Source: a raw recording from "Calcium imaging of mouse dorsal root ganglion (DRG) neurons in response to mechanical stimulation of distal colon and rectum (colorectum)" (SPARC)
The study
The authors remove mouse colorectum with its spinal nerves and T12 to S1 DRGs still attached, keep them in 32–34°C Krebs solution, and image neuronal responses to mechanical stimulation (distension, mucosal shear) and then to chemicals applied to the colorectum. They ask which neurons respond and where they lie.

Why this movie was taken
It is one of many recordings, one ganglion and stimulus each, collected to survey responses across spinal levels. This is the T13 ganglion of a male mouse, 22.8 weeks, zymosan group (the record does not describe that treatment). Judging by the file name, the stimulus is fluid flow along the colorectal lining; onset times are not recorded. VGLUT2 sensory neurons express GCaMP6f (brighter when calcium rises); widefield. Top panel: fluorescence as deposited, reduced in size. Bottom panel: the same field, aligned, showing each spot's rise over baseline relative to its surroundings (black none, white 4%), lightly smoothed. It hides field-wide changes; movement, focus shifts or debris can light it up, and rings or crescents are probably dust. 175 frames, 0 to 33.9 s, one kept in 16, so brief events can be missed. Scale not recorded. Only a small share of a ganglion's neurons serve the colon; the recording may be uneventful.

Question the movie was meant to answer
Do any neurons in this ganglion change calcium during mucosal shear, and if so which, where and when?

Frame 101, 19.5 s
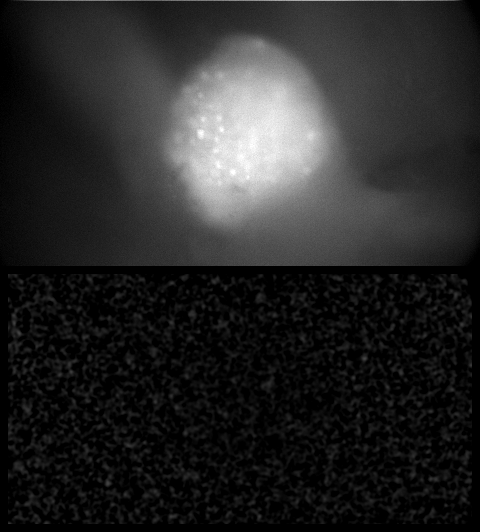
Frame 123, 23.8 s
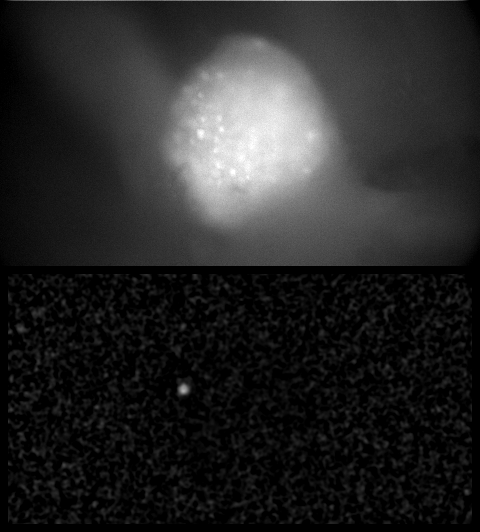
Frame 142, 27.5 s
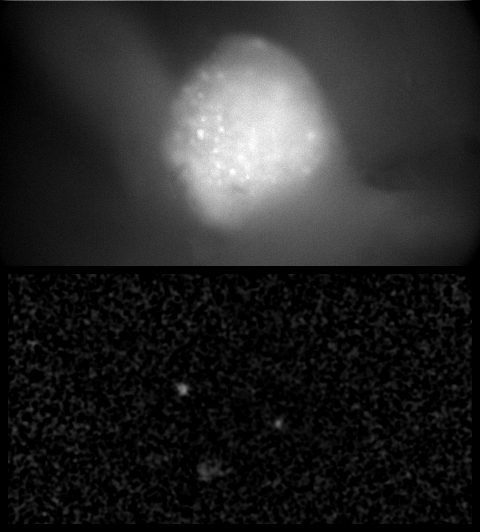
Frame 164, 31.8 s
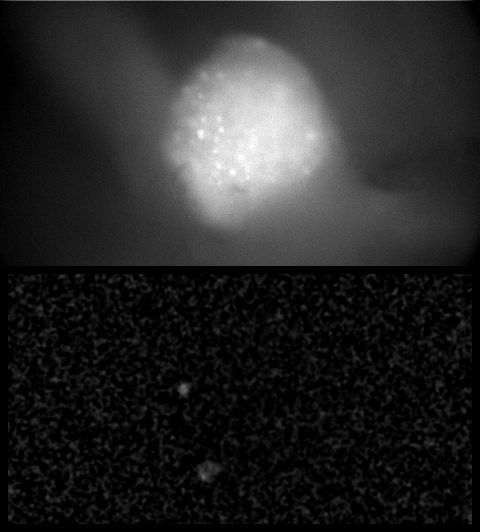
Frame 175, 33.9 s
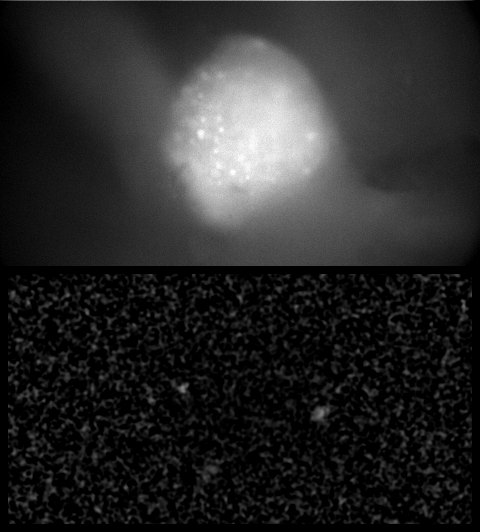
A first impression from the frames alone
A silent flank neuron switches into repeated calcium reloading that lasts to the end of the recording. Seen: the soma is dark until about 20 s. It makes a small rise peaking near 21.0 s, then a larger one peaking near 24.0 s, with further reloads near 26-27, 28.4 and 32-33 s. After about 22 s it never returns to baseline, and its centre does not move. Known: isolated GCaMP6f transients in colorectal DRG somata recover in 1-2 s [PMC6513768], so 12 s of sawtooth elevation needs repeated spikes. Inference: a small first step followed by a larger, sustained one looks like a slowly adapting afferent recruited by a stimulus that starts or strengthens near 20 s, or by repeated contractions or flow pulses. The summary reports that another soma in a second shear recording of this ganglion showed similar 20/21/24 s timing. That would suggest a fixed stimulus schedule, but the match was noticed afterwards and cannot be seen in this movie.

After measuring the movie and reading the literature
Late-starting neuron keeps firing during colon flow
One sensory nerve cell, quiet for 20 seconds, became active during a gut-flow recording and stayed active with at least one clear re-firing until the end, but what started it could not be established.

What starts this cell cannot be tested here: there are no valve, pressure or contraction records and no no-flow recording of the plane. What follows concerns one soma of seven active in this movie.

The cell is real. On the left flank of the T13 ganglion it is flat until about 20 s, rises 1.3% near 21 s, dips, reaches 4.2% near 24 s, and remains up 2.7% at the end. No control site among 323 rose more than 0.37% over the sustained period. The signal is in the deposited fluorescence with or without registration, so display smoothing did not make it; reduced size and widefield blur could hide a second, overlapping cell.

Is it reloading? Partly. The dip after 24 s and the rise at 28.4 s exceed all 314 controls. The re-rises near 26-27 and 32-33 s are each matched by one control, and a count of four bouts is no more than a smooth plateau with noise would give (p=0.24), although the overall fast modulation is larger than noise. Decays elsewhere in this ganglion have time constants of 1.9-2.95 s, so fast recovery is a weaker argument than the first reader thought. Continued spiking is still the best reading, and is inferred.

Is it movement? Against my reading, the soma's changes correlate with slow vertical tissue motion (r = -0.37, beyond all circular shifts), and the tissue creeps back between 27 and 30 s, when the 28.4 s peak occurs. The peak is more than twice any control, so motion is unlikely to make it, but contraction could drive both.

Was a stimulus starting near 20 s? The sharp displacement comes at about 7 s here and 5 s in the Lyr2 shear movie; the two other shear movies shift only gradually. If these mark flow onset, which is inference, the cell joined late. Other cells here start at spread times and one is on from the start. Yet the reported match is better than I first estimated: a different soma in Lyr2 has nearly the same two steps, and circular shifts give P of about 0.02. That window was chosen after seeing the match; one of 17 other shear somata matches, a T12 cell only loosely, and the L6 movie not at all.

The same soma showed no clear rise in the single same-plane distension movie, which fits either a shear-sensitive cell or an irregular one. The nearest paper opened, PMC7991386, describes low-rate shear firing and summing signals, so this is a known kind of activity; only this cell's late start is left as new, with figures unchecked.

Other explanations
1. Stimulus onset or step near 20 s, shared schedule (about 20%, raised after). For: the Lyr2 soma steps at 20.1 and 23.2 s; zero-lag match r=0.96, and circular-shift nulls give P=0.016-0.019 for 6 or 17 somata. This replaces my earlier rough 14% estimate, which understated the match. Lyr2 background also brightens at 20-22 s. Against: the 17-26 s window was chosen after the match was noticed, so P is nominal; 1 of 17 shear somata match, next best 0.81 (T12, starting 18.3 s); derivative r 0.58 is equalled by the unrelated cell D (0.57); no displacement at 20 s in the main movie.
2. Delayed recruitment within continuing flow, or contractions (about 35%). For: shear-sensitive classes are known; soma signal is related to slow tissue motion (r=-0.37), as contraction might give. Against: no contraction or flow record; tissue returns toward rest at 27-30 s but the cell stays active, so firing may outlast the flow.
3. Ongoing or irregular discharge unrelated to the stimulus (about 35%). For: spread starts; a cell active at time zero; B also switches on at 30 s in distension. Against: 20 s of silence first; the same soma showed no clear rise (at most 0.9%, beside a dust crescent) in 1 distension movie; the timing match.
4. Movement, focus or dust (about 4%). For: the motion correlation and the creep at 27-30 s. Against: 28.4 s rise 2.28% v control maximum 0.94%; same values without registration; compact spot.
5. Two overlapping cells giving separate peaks (about 5%). Centroid moves under 0.5 px, but exact vertical overlap in widefield cannot be excluded.
6. One trial seen by two cameras (about 2%). Displacement times differ, 6.9 v 5.0 s, and neither mapped site lights up; mapping is uncertain.

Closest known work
Nearest: PMC7991386 (opened): same laboratory, preparation, stimulus, T13; low-rate shear firing and baseline summation. Left as new: only this cell's late start and continuing elevation, 1 soma.
PMC6513768 (opened): same method, L5-S1; soma signals return in 1-2 s and sum above 0.5 Hz, as the first reader cited; differs in spinal level and 27 s trials.
PMC11017743 (opened in part): spontaneous DRG activity in inflamed mice by GCaMP6s, blocked by lidocaine; differs in tissue and sensor.
PMC3791392 (opened in part): colon stretch gives maintained calcium transients in rectal afferent endings; differs in stimulus and site.
PMC6288476 (not opened, search hit): review of colorectal spinal afferents.

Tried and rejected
- Display effects: the finding is in the top panel, which is reduced in size but not time-smoothed; bottom-panel smoothing could not create it. Keeping 1 frame in 16 (about 0.19 s) can hide single spikes and detail but not make a 14 s elevation. Size reduction and widefield blur could merge cells. Base level from the first 19 s; my own smoothing was used for correlations and drive peaks.
- Motion cause: not supported by size, but the correlation is reported.
- Four distinct bouts: not supported as a count (p=0.24); two secure, two marginal.
- My earlier statement that the Lyr2 template fits many unrelated cells equally well: withdrawn. Their best is 0.93 at other lags, against 0.96 at zero lag.
- Slow +0.6% in distension: difference image shows a dust crescent, not a soma.
- Tiny blip at 7.6 s in the bottom panel: falls on the displacement, not counted.
- Clock check from distension steps: rough only.

